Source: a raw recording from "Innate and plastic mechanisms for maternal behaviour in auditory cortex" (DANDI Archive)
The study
Isolated mouse pups emit ultrasonic distress calls, and virgin females can come to retrieve them while co-housed with a mother and litter. The authors imaged calcium in excitatory or inhibitory neurons of female auditory cortex during tones, recorded pup calls and tempo-morphed calls, to ask how much call sensitivity is innate and how experience and oxytocin shape it.

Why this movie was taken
It belongs to a series following this C57BL/6 virgin at baseline, first retrieval and 24 h later; this is the 24 h session. In vivo two-photon imaging of a calcium indicator (type not recorded) in inhibitory neurons; a cell brightens as calcium rises with firing. Pup calls morphed in tempo (changed interval between syllables) were played, but sound times are not stored. The file label includes 'p26_2800ms'; p26 is listed as a prototype call, and the meaning of 2800 ms is not explained. One grey panel, about 3.9 frames per s, 0 to 59.14 s, cut from raw frames 165-398 of 420. Three-frame running mean (0.8 s), slight smoothing, fixed contrast, 1.5-fold enlargement; no motion or bleaching correction. Scale not recorded; the view may be rotated or mirrored. Not chosen for its content, so it may be uneventful.

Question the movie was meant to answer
Do inhibitory neurons in auditory cortex change their calcium signal while tempo-morphed calls are played, and if so which cells, when and how strongly?

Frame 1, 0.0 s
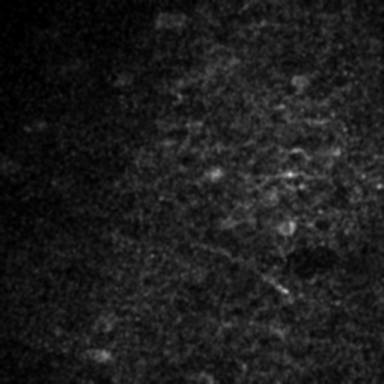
The inhibitory neurons of this virgin female's auditory cortex make up a sparse GABA-releasing network that sets the gain and timing of nearby excitatory cells. In cortex generally, sound-driven thalamic and local excitatory input makes such cells fire, calcium enters through voltage-gated channels, and the indicator brightens, then decays more slowly than the spikes. Because pup calls are rhythmic, inhibition that follows or adapts to syllable timing could help select the preferred tempo. This session, a day after first retrieval, asks which cells respond to tempo-morphed calls.

Only a handful of cell bodies stand out, as expected for a labelled minority. One soma near the large dark gap has a bright rim around a dimmer centre, consistent with indicator kept out of the nucleus. Thin processes, probably dendrites or axons, cross the plane, one with a bright swelling that could be a varicosity or a small soma grazed by the plane. They run through a faint neuropil haze, and the unlabelled gap is probably a blood vessel. The fading toward one side probably reflects uneven expression or optical access.

Most somata are dim, so the network may be near resting calcium, but one frame cannot separate firing from strong indicator expression.

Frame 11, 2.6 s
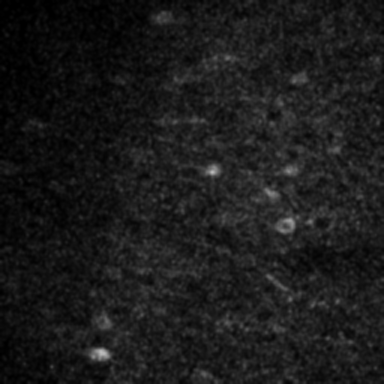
The cortex appears to be moving through the imaging plane, so most of this change probably reflects which part of each inhibitory neuron is sampled rather than its firing. The curved process and the long fibres around the swelling are nearly lost by 1.3 s, partly return near 2 s, then fade again. Meanwhile the soma beside the vessel blurs from a partial rim into a dim disc near 1 s and then opens into a clean ring around a dark nucleus, while the presumed vessel loses its sharp outline. Calcium cannot remodel anatomy this way; brain movement from breathing, pulsation or body motion could.

The swelling now looks like a rounded cell body, favouring the grazed-soma reading over a varicosity.

Two somata brighten over the first 1.5 s. The one near the lower edge gains about half its starting signal and keeps it, while the one left of the rounded cell rises by about a fifth and is almost back to its start by 2.6 s. Firing may contribute, but sectioning nearer their centres would do the same, and a ring-shaped neighbour of the lower soma sharpens alongside it, so neither is yet a convincing call response.

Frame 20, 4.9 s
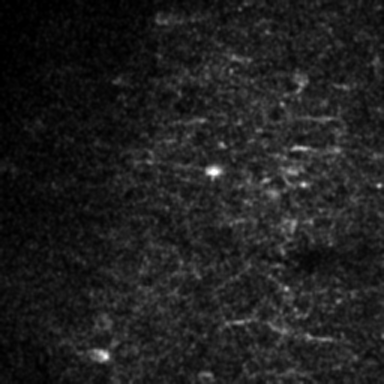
The brain probably shifts again relative to the focal plane, this time bringing a layer rich in inhibitory neurites into view. Up to about 4.1 s the plane stays on cell bodies, with the ring-shaped soma by the vessel sharp and a long oblique fibre traceable near it. Within the next second that ring breaks up and much of the fibre is lost, while many thin processes and bright puncta, perhaps varicosities, appear elsewhere. One soma on the far side of the field now shows a short process leaving it, probably a proximal dendrite. Firing could brighten neurites, but would not dissolve a neighbouring soma's outline.

The soma left of the former swelling is dimmest at 3.6 s and then climbs by about 70% to its brightest at 4.9 s. Nearly half of that climb comes before the neurites begin to appear near 4.6 s, so a calcium rise is possible, since movement and arousal can recruit cortical interneurons. Small earlier depth changes could still produce it. The bright lower soma dips slightly near 3.3 s and recovers, without a clear transient.

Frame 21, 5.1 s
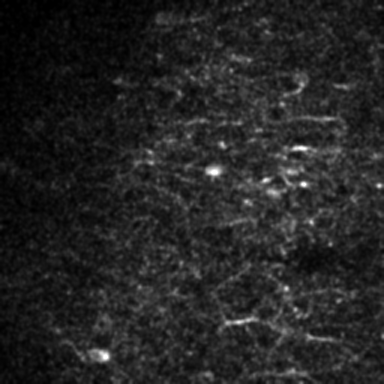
The inhibitory neurites come further into view within a quarter of a second, probably mainly because the tissue is still settling into the neurite-rich plane. Processes sharpen in widely separated places: the oblique fibre beside the vessel becomes traceable again and appears to bend down toward a bright neurite segment, a long process lengthens across the upper field, and puncta brighten right of the compact bright soma. The bright lower soma now shows a curved process leaving it, probably a proximal dendrite.

Calcium may also be rising in some of these cells. The lower soma gains about 15% and begins to clip, the neuropil haze rises by a similar fraction, and a small soma near the puncta brightens too, whereas the compact soma does not change. A shared burst would raise soma and dendrite together like this, but so would a plane that cuts both more squarely. The puncta could be varicosities or cross-cut dendrites. Because each frame averages about 0.8 s, the true shift may have been more abrupt. No cell yet shows a convincing call response.

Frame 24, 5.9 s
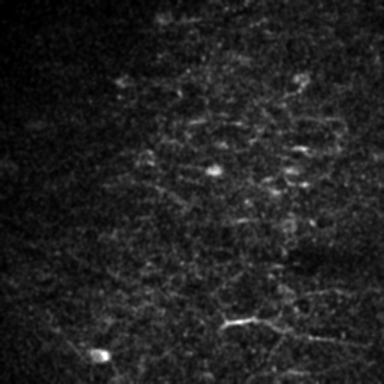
The inhibitory neurites leave focus more slowly than they arrived, so the cortex is probably easing back in depth. The puncta to the right of the compact soma hold until about 5.4 s, then dim together, and the long upper process fades with them. Over the same interval, a cell in the upper right changes from a faint ring with a bright hooked process to a brighter soma with a weaker process, and a broken ring, probably another soma, becomes clearer left of the compact cell.

Calcium decay after a burst could look partly similar, because thin neurites usually clear calcium faster than somata. The neurite below the vessel peaks only near 5.6 s and joins its neighbouring segment into one continuous, branching process, probably a dendrite lying in the new plane; this later timing fits refocusing.

The lower soma fills out further by 5.4 s and stays clipped to 5.9 s while the neurites around it fade. That order suits a real calcium rise in this cell, although a better-centred cut could also hold it bright. The compact soma dims slightly, so the two are not driven together.

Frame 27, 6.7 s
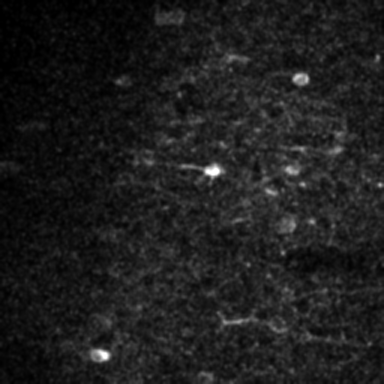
The upper-right inhibitory neuron probably takes in calcium here, while the cortex continues its slow return to a plane through cell bodies, with much of the change done by 6.4 s. Its soma brightens by about 30%, to its highest level so far, as its hooked process disappears. A process leading and a soma following could be a burst, though the depth change certainly adds to it. The soma just above the vessel fills out into a rounder disc, and the vessel gap regains a clearer edge. Meanwhile thin neurites fade across the field, and the process beside the lower soma disappears.

The branching process below the vessel dims and breaks up, and a faint ring emerges where it bent. Part of what I called one continuous dendrite may therefore be the rim of another soma, with dendrites leaving it on both sides.

The compact soma brightens from 6.1 s and shows a process extending away from the vessel plus a short stub, probably proximal dendrites. It is another candidate for a calcium rise, since spikes can invade such dendrites, but its new processes appear during the refocusing. The lower soma remains clipped, well above its level before the shift, so a short burst shared by several inhibitory cells is possible.

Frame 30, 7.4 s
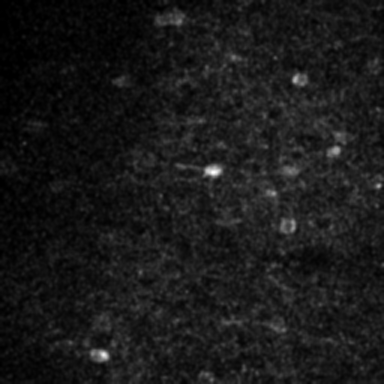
Several inhibitory neurons lose brightness together here, probably through another depth shift plus calcium clearing in some of them. Most of the change falls between 6.9 and 7.2 s, as the plane moves from inhibitory neurites to cell bodies. The soma just above the vessel opens from a filled disc into a ring around a dark nucleus while the vessel edge blurs, the same pairing seen near 2.6 s, so the tissue may be revisiting that depth.

The long upper process vanishes, and the bright patch at its far end becomes a small rounded soma. That process could be its dendrite, though two separate cells overlapping in depth would look similar. The process below the vessel also fades.

The lower soma loses about a quarter of its signal and drops off the display ceiling, ending a stretch of raised brightness that began near 5 s. The upper-right soma falls by about a fifth and the compact soma by a similar fraction, with its short stub lost and its longer process thinner. The lower and upper-right somata stay in view as they dim, so falling calcium after a brief shared burst is a fair reading, though refocusing could produce part of each loss.

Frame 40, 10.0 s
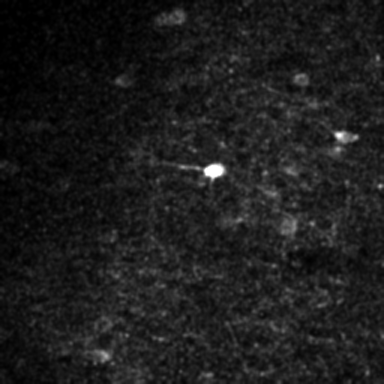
The cortex probably drifts in depth again, more gradually than before, while the compact inhibitory soma may add a real calcium rise. From about 8.7 s two neighbouring cells on the far right trade places: the lower soma fades as the upper one brightens into a spindle with a tapered end, probably a proximal dendrite. The ring above the vessel loses its clear nucleus. The lower soma near the field's edge keeps dimming to 9.2 s, then recovers slightly. Refocusing explains these opposite changes best.

The compact soma brightens steadily from 7.9 s to 10.0 s, and its saturated area grows about sixfold after 8.2 s, so the display ceiling hides the size of the rise. Its downward process appears by 7.9 s, before this rise, so focus alone can reveal it. The long process returns later with the soma and lengthens, as spikes spreading calcium into a dendrite could produce, but so could better alignment with the plane. The spindle rises alongside it, which favours a shared depth change. It remains a candidate for activity, though without sound times it cannot be called a call response.

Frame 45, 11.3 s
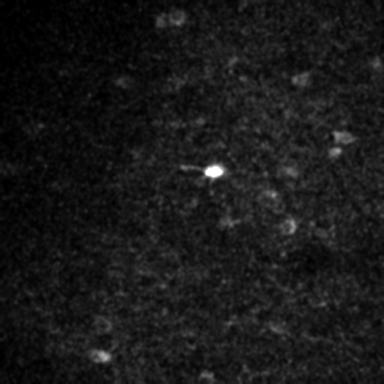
The cortex probably drifts back toward the cell-body plane it left after 7.4 s, largely reversing the last depth change. Little moves until about 10.5 s. Then the far-right neighbours trade back, the upper spindle dimming as the lower soma becomes compact, and the soma above the vessel reopens into a partial ring as the vessel edge blurs. This is the third appearance of that pairing. Fine neurites and neuropil fade together. The lower soma near the field's edge brightens by about a quarter to 10.8 s, then falls back by 11.3 s, roughly in step with the neuropil, so it gives no separate sign of firing.

The compact soma's long process fades from its far end inward after 10.5 s, and its downward process nearly disappears. The soma itself stays clipped at the display ceiling, its saturated area shrinking clearly only by 11.3 s. Calcium clearing faster from a thin dendrite than from a soma would give this order, but so would a tilted dendrite leaving focus. Because the dendrite's return and loss both track depth, the case for a calcium rise weakens.

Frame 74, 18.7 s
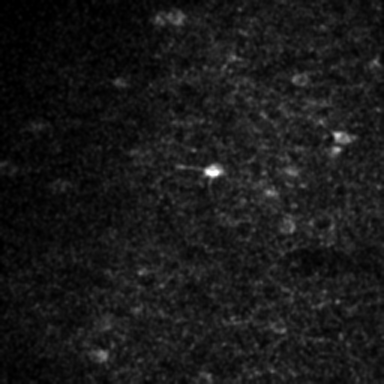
The compact inhibitory soma probably ends a bout of elevated calcium here, although a depth shift hides how fast it fell. It stays at the display ceiling with both processes visible through 13.8 s. By 14.8 s it is dim and blurred, and its processes are nearly gone. The far-right spindle loses its sharp outline and about a third of its signal at the same moment, and the ring above the vessel clears, so the plane moved too. Near 15.6 s the neurites to the right of the compact cell return for about a second, as the plane passes again through the neurite-rich depth.

The better evidence comes as the tissue drifts back. At 17.4 s the far-right pair and the ring above the vessel look much as they did at 11.3 s, yet the compact soma is clearly dimmer. By 18.7 s the spindle and the compact cell's thin processes have returned, but the soma has only partly recovered. I now think I discounted its calcium rise too strongly at 11.3 s: refocusing alone fits this mismatch poorly, though small unseen depth differences remain possible.

The late brightening could be refocusing, renewed firing or both. The spindle falls and recovers alongside the compact cell, so the activity cannot be called specific to one neuron, and its link to calls remains untestable.

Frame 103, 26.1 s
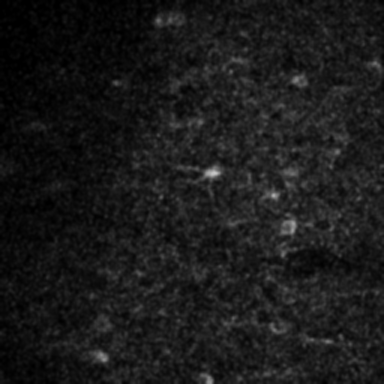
The compact inhibitory soma probably has a second bout of raised calcium, again on top of tissue movement. It is dimmer at 20.0 s and fills to the display ceiling with bright processes by 21.2 s. Its saturated area is largest near 21.8 s, less than half that by 23.0 s, and gone after a sharp fall between 23.6 and 24.3 s. The rise is ambiguous, because the far-right spindle brightens with it by about half, as a shared focus change would produce.

The later order is more telling. The spindle almost disappears by 23.6 s while the compact soma remains bright, so its brightness does not simply follow the depth change that hides its neighbour. The final fall, to about half within 0.8 s, leaves the ring above the vessel sharp and nearly unchanged. Then at 26.1 s the plane catches the compact cell's dendrites, including a newly visible branch, yet the soma stays well below its earlier level. Falling calcium explains this well, though a plane grazing the soma's edge is still possible.

Distant fibres appear by the end, marking another depth shift. Apart from the spindle's early rise no other soma shows a matching bout, and without sound times its trigger, call or spontaneous activity, is unknown.

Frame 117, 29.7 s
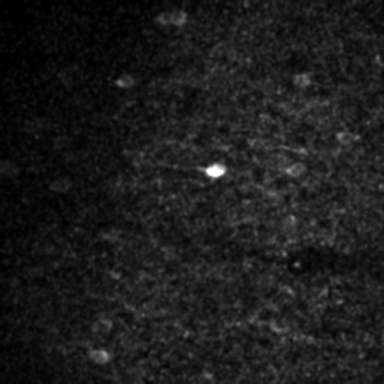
The compact inhibitory soma brightens again, probably through both renewed calcium entry and a depth drift that carries the plane closer to its middle. The first step, by 26.6 s, is the better sign of firing: the soma brightens while its downward dendrite and the ring above the vessel look almost unchanged, although a small soma between them already dims slightly.

After that, depth dominates. The downward dendrite is nearly gone by 27.4 s, the ring fades and is lost by 29.2 s, and a fiber below the vessel appears only briefly, around 28 s. The soma to the right of the compact cell opens into a ring, and the upper-left soma grows from a spot to a disc, as cells cut nearer their centers would.

The compact soma is broadest and clipped at 29.7 s, so its peak is hidden. This makes a grazed edge more plausible at 26.1 s than I allowed, weakening the case for a calcium fall there. No shared network response is evident.

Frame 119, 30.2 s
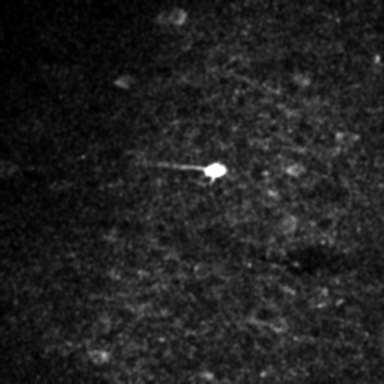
The compact inhibitory soma probably holds more calcium now than at any point in the last few seconds, although the cortex is changing depth again. Over half a second its clipped area doubles, its long process thickens and brightens outward from the soma, and its short downward dendrite returns. Spikes spreading into proximal dendrites would fit, but so would a plane better aligned with them.

The depth change is clear elsewhere: the soma above the vessel re-emerges as a faint disc, an oblique fibre appears in the upper field, and the short process to the right of the compact cell fades. Because the above-vessel soma and downward dendrite were also in view at 26.1 s, when the compact soma was much dimmer, this partial return supports a real calcium rise since then and restores some of the confidence I withdrew at 29.7 s.

Many other cells brighten in the same half second: the neuropil, the soma to the right of the compact cell, the small soma near it, the far-right cells and the lower soma all gain roughly 15 to 40%. A shared rise in inhibition is possible, but a plane that samples more labelled tissue would lift everything in this way too.

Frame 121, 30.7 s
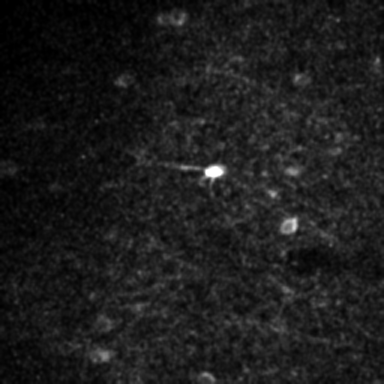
The inhibitory neuron above the vessel probably adds some calcium as the cortex slips back toward the depth sampled near 26.1 s and cuts it closer to its middle. Its soma goes from a faint disc to a partial ring by 30.5 s and a sharp ring by 30.7 s, with a pointed upper corner that is probably the base of a dendrite. The newly resolved nucleus points to focus, but the cell is now about a fifth brighter than in any of its earlier sharp cuts, which focus alone does not explain easily. A soma at the lower edge likewise opens into an arc, while the far-right spindle and the process near the lower edge below the vessel fade.

The compact soma's clipped area shrinks, mostly after 30.5 s, and its long dendrite dims distally. Yet its downward dendrite lengthens and a second short process appears, so focus alone could explain these opposite changes. It remains at the display ceiling with the ring above the vessel sharp, a combination that accompanied a dimmer soma at 26.1 s. This strengthens the case for higher calcium now, though not for a call response.

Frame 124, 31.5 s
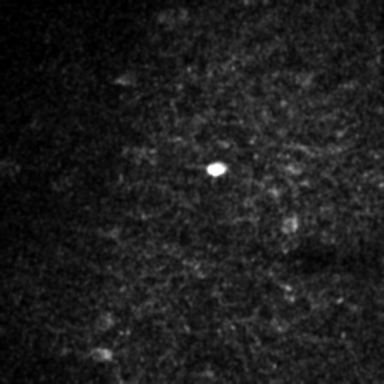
The cortex probably shifts depth again, back toward the plane of about 29.7 s, leaving the compact inhibitory soma well sampled while its dendrites leave view. Its long process fades steadily from the far end, its downward process has shrunk to a trace by 31.2 s, and only a faint stub of the long one remains at 31.5 s. Thin dendrites usually clear calcium faster than a soma, so the end of a burst could give this order. However, the ring above the vessel is brightest at 31.0 s and then dims and breaks up, losing about a quarter of its signal. The upper somata and the arc at the lower edge fade, and a wavy fibre and fine puncta emerge elsewhere. That favours refocusing, though falling calcium in the ring-shaped cell may contribute.

The compact soma stays clipped throughout. Its saturated area contracts by about a third to 31.0 s, then refills by 31.5 s and becomes rounder. A cut nearer its middle explains the refilling without new firing, though calcium may still be high. The lower soma looks more compact but shows no clear transient, so no shared inhibitory response is evident.

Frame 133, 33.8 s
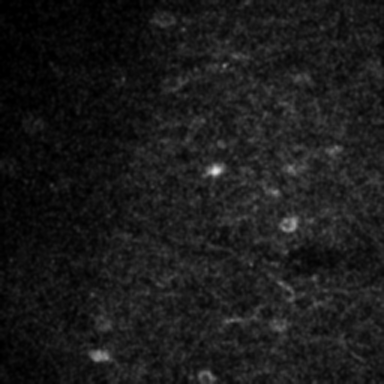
The inhibitory neuron near the lower edge probably begins to take in calcium here, while the compact soma lets its own fall. The lower soma climbs by about 45% from 31.5 s and just clips at 33.0 s, although the neuropil around it fades slightly. It then dims by 33.8 s, probably because the plane shifts.

The compact soma probably ends the bout that began near 26.6 s, with the same depth shift exaggerating the final drop. It stays clipped to 31.7 s, has a smaller saturated area by 32.3 s, changes little to 33.0 s, then dims sharply by 33.8 s. The early loss is the better evidence. At 33.0 s the soma to its right and the blurred ring above the vessel look much as they did at 31.5 s, yet the compact cell has not refilled. The upper-left soma has faded by then, however, so the depths do not match exactly.

Depth contributes more to the last step. The ring above the vessel sharpens, a soma at the lower edge becomes a full ring, and neurites below the vessel come into view as the fine texture above fades. The lower cell rises as the compact one falls, so they are not driven together, and neither trigger is known.

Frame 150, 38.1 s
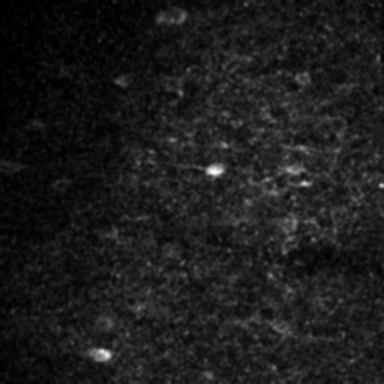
The inhibitory neuron near the lower edge probably fires a strong burst here, its largest calcium transient so far. Its signal more than doubles between 33.8 and 35.3 s, stays near its peak at the display ceiling to about 36.0 s with a short process showing, then takes about 1.3 s to lose most of the rise. The ring above the vessel stays sharp to 36.1 s and the neuropil is flat, so no large depth change accompanies the rise. A faint ring-shaped neighbour just above the active cell brightens only slightly and persists to 37.4 s while the active soma fades, which also favours calcium entry and clearance over focus. Because the display is clipped, the true rise was larger.

The compact soma is out of step: it is dim at 35.3 to 35.8 s, then reaches the ceiling by 36.6 to 37.4 s as its long dendrite returns. The ring above the vessel fades then, so refocusing probably contributes. Neurites and puncta appearing by 38.1 s suggest another depth shift, and the lower soma stops fading at about the same time. These staggered changes argue against shared inhibitory drive, and the trigger remains unknown.

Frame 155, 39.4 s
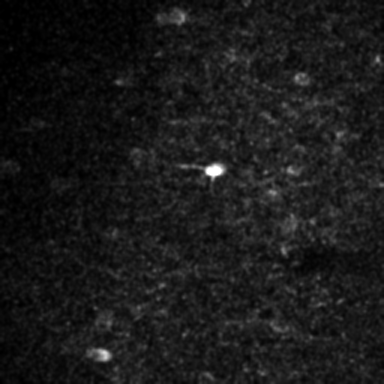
The compact inhibitory soma probably takes in more calcium here, though the cortex is also easing from a neurite-rich depth into one through cell bodies. The bright neurites to its right fade steadily from 38.1 s and are mostly gone by 38.9 s, the soma beside them shrinks to a small arc, and the upper-right neuron resolves into a clean ring by 39.2 s.

The compact cell changes on a different schedule: it is flat to 38.4 s, then its clipped area grows steadily to 39.4 s, well after the neurites began to fade. Its long dendrite brightens and its downward dendrite emerges with it, and both persist to 39.4 s. Spikes spreading into proximal dendrites would fit this rise, but a better-aligned plane would too, and clipping hides its true size.

The lower soma brightens slightly to 38.7 s and then dims by about a fifth. A small renewed calcium rise on the tail of its burst is possible, but the depth change could produce it. The late opposite trends of the two cells again argue against a shared inhibitory drive.

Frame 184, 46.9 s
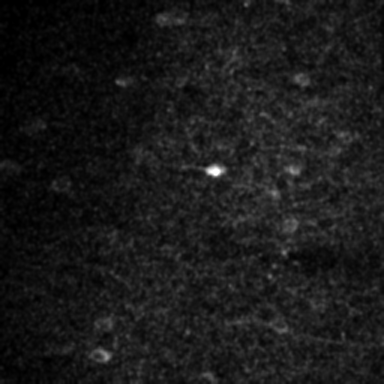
The compact inhibitory soma probably carries one raised-calcium bout into this interval and adds another, while the cortex moves less than before. It stays clipped with both dendrites bright to 40.7 s, shrinks by 42.0 s with its downward dendrite nearly lost, then refills by 44.3 s as both return. By 46.9 s its saturated core has contracted again and only a faint long process remains. Soma and dendrites changing together fits spikes spreading into the dendrites and then clearing.

Nearby somata largely stay in view, favouring cell-specific activity. Still, the ring above the vessel is clearest at 42.0 and 46.9 s, when the compact cell is reduced, so small depth shifts probably contribute. Two cycles are too few to infer call-locked timing.

The lower soma dims gradually and ends as a ring around a dark nucleus. This fits continued calcium clearance after its burst, though a new cut through the cell could also expose the nucleus. No shared inhibitory response is evident.

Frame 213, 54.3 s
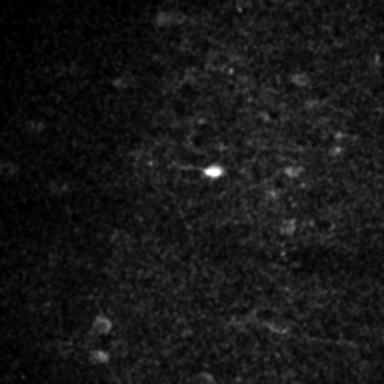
The compact inhibitory soma probably drops to low calcium and then starts another bout, with depth shifts distorting both steps. It slips below the display ceiling near 48.6 s, just as the neurites to its right flash into view for about a second, recovers briefly at 49.4 s, and reaches its lowest point at 50.2 s. It is back at the ceiling by 51.2 s and broadest at 53.0 s, with a thick long dendrite and a clear downward one. It contracts by 54.0 s and is partly refilled at 54.3 s.

The rise from 50.7 to 51.7 s is the best evidence for firing: the soma above the vessel and the compact cell's downward dendrite are in view at both times, yet the compact soma brightens by about half. Still, the far-right lower soma fades across that step, so the depths do not match fully. By 53.0 s the soma above the vessel has also dimmed, so better alignment may add to the peak.

The lower soma changes from a ring to a small, filled disc without rebrightening, so its ring at 46.9 s probably owed more to sectioning than to calcium clearance. Its neighbour above brightens twice, near 51.7 s and again by 54.3 s. A soma at the lower edge rises with the first of these, so a local depth shift is the simpler reading. No shared inhibitory response is evident.

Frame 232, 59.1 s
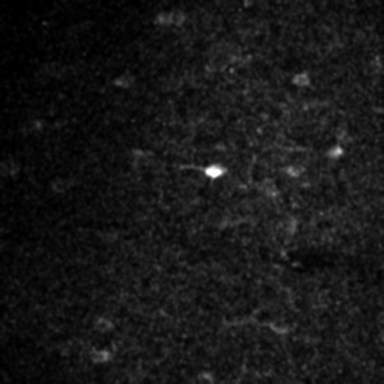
A far-right inhibitory neuron probably fires near the end, while the compact soma's last rise may be mostly a change of depth. The lower of the far-right pair is almost invisible at 57.1 s, turns bright by 58.4 s and is only slightly dimmer at 59.1 s. Focus contributes, since the upper-right cell sharpens into a ring then. Yet at 55.0 s the surrounding tissue looked much the same while this neighbour was about half as bright. It now exceeds any level it reached earlier, and it stays bright as the soma above the vessel fades. A calcium rise is therefore likely.

The compact cell swells at 55.0 s, contracts by 55.8 s, and is smallest at 57.3 s with its long dendrite nearly lost. By 58.4 s it has refilled and the dendrite is bright, and the soma stays large to 59.1 s as the dendrite weakens. Its brightness at 55.0 and 58.4 s is the same at this similar depth, so refocusing may be enough. The lower soma near the field's edge shows no matching increase, so any shared drive is limited.

Over the recording, a few inhibitory cells probably change calcium, each mostly at its own time, but without sound times and with persistent movement, none can be called call-responsive.

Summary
Inhibitory neurons in auditory cortex release GABA onto nearby cells and set the gain and timing of their responses. When they fire, calcium enters and the indicator brightens. Here a few cells probably did this, mostly at different times, while the tissue repeatedly shifted in depth.

Between about 5 and 7 s many neurites, the neuropil, the neuron near the lower edge and an upper-right cell brightened close together. The plane moved then, but both somata were brighter than in later frames of similar depth, so a brief shared burst is possible. The lower neuron gave the clearest transient: it began to rise near 31.5 s, more than doubled from 33.8 to 35.3 s, and had lost most of that rise by 37.6 s. The soma above the vessel changed mainly through sectioning, but probably also held extra calcium at 30.5 to 31.2 s. A far-right cell probably fired at 58.4 to 59.1 s.

The compact soma was bright from about 8.7 to 14.1 s, 21 to 23.6 s, 26.6 to 33 s and, with dips, after 36.6 s, with lows at 24.3, 35.3 and 50.2 s. Much of this follows depth, with calcium probably added.

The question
The movie answers this partly. Some inhibitory neurons probably change calcium during the recording, but whether calls cause it cannot be answered, because sound times are missing.

The lower cell is the strongest case: its rise at 33.8 to 35.3 s came with flat neuropil and a sharp ring above the vessel, and no other frame of similar depth shows it as bright. The far-right cell at 58.4 s is next. The compact cell changes most often but less securely: the look of the surrounding tissue alone predicts about 60% of its variation, against about 20% for the lower cell. Its best evidence is that it was about half as bright at 26.1 s as at 30.7 s, at closely matching depth. True strength cannot be measured, because clipping hides the peaks and depth shifts alter every cell. One session also cannot show tempo preference or an effect of retrieval experience.

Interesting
1. The compact and lower cells were active at different times: the lower cell peaked near 35.6 s while the compact one was dim. They may receive different inputs or belong to different interneuron classes. Confidence is moderate. Motion-corrected volumetric imaging with sound times, then subtype staining, would test this.

2. The near-simultaneous brightening at 5 to 7 s, and several of the compact cell's rises, coincided with depth shifts. Firing could follow body movement or arousal rather than sound; in auditory cortex, individual interneurons can be raised or lowered by arousal (PMC10216262). Refocusing alone could also produce the link, most strongly for thin processes, since somata change less with small axial shifts (PMC7318612). Confidence is low. Recording pupil and movement alongside a calcium-insensitive reference fluorophore would separate these.

3. The compact soma looked filled even when dim and unclipped, whereas the somata above the vessel and near the lower edge at times showed a dark nucleus. Indicator may have entered the compact cell's nucleus, which in other work can follow excessive expression and accompany neuronal dysfunction (PMC10213453), though an off-centre cut could hide a nucleus. Confidence is low. An unclipped depth stack and measured decay times would test it.

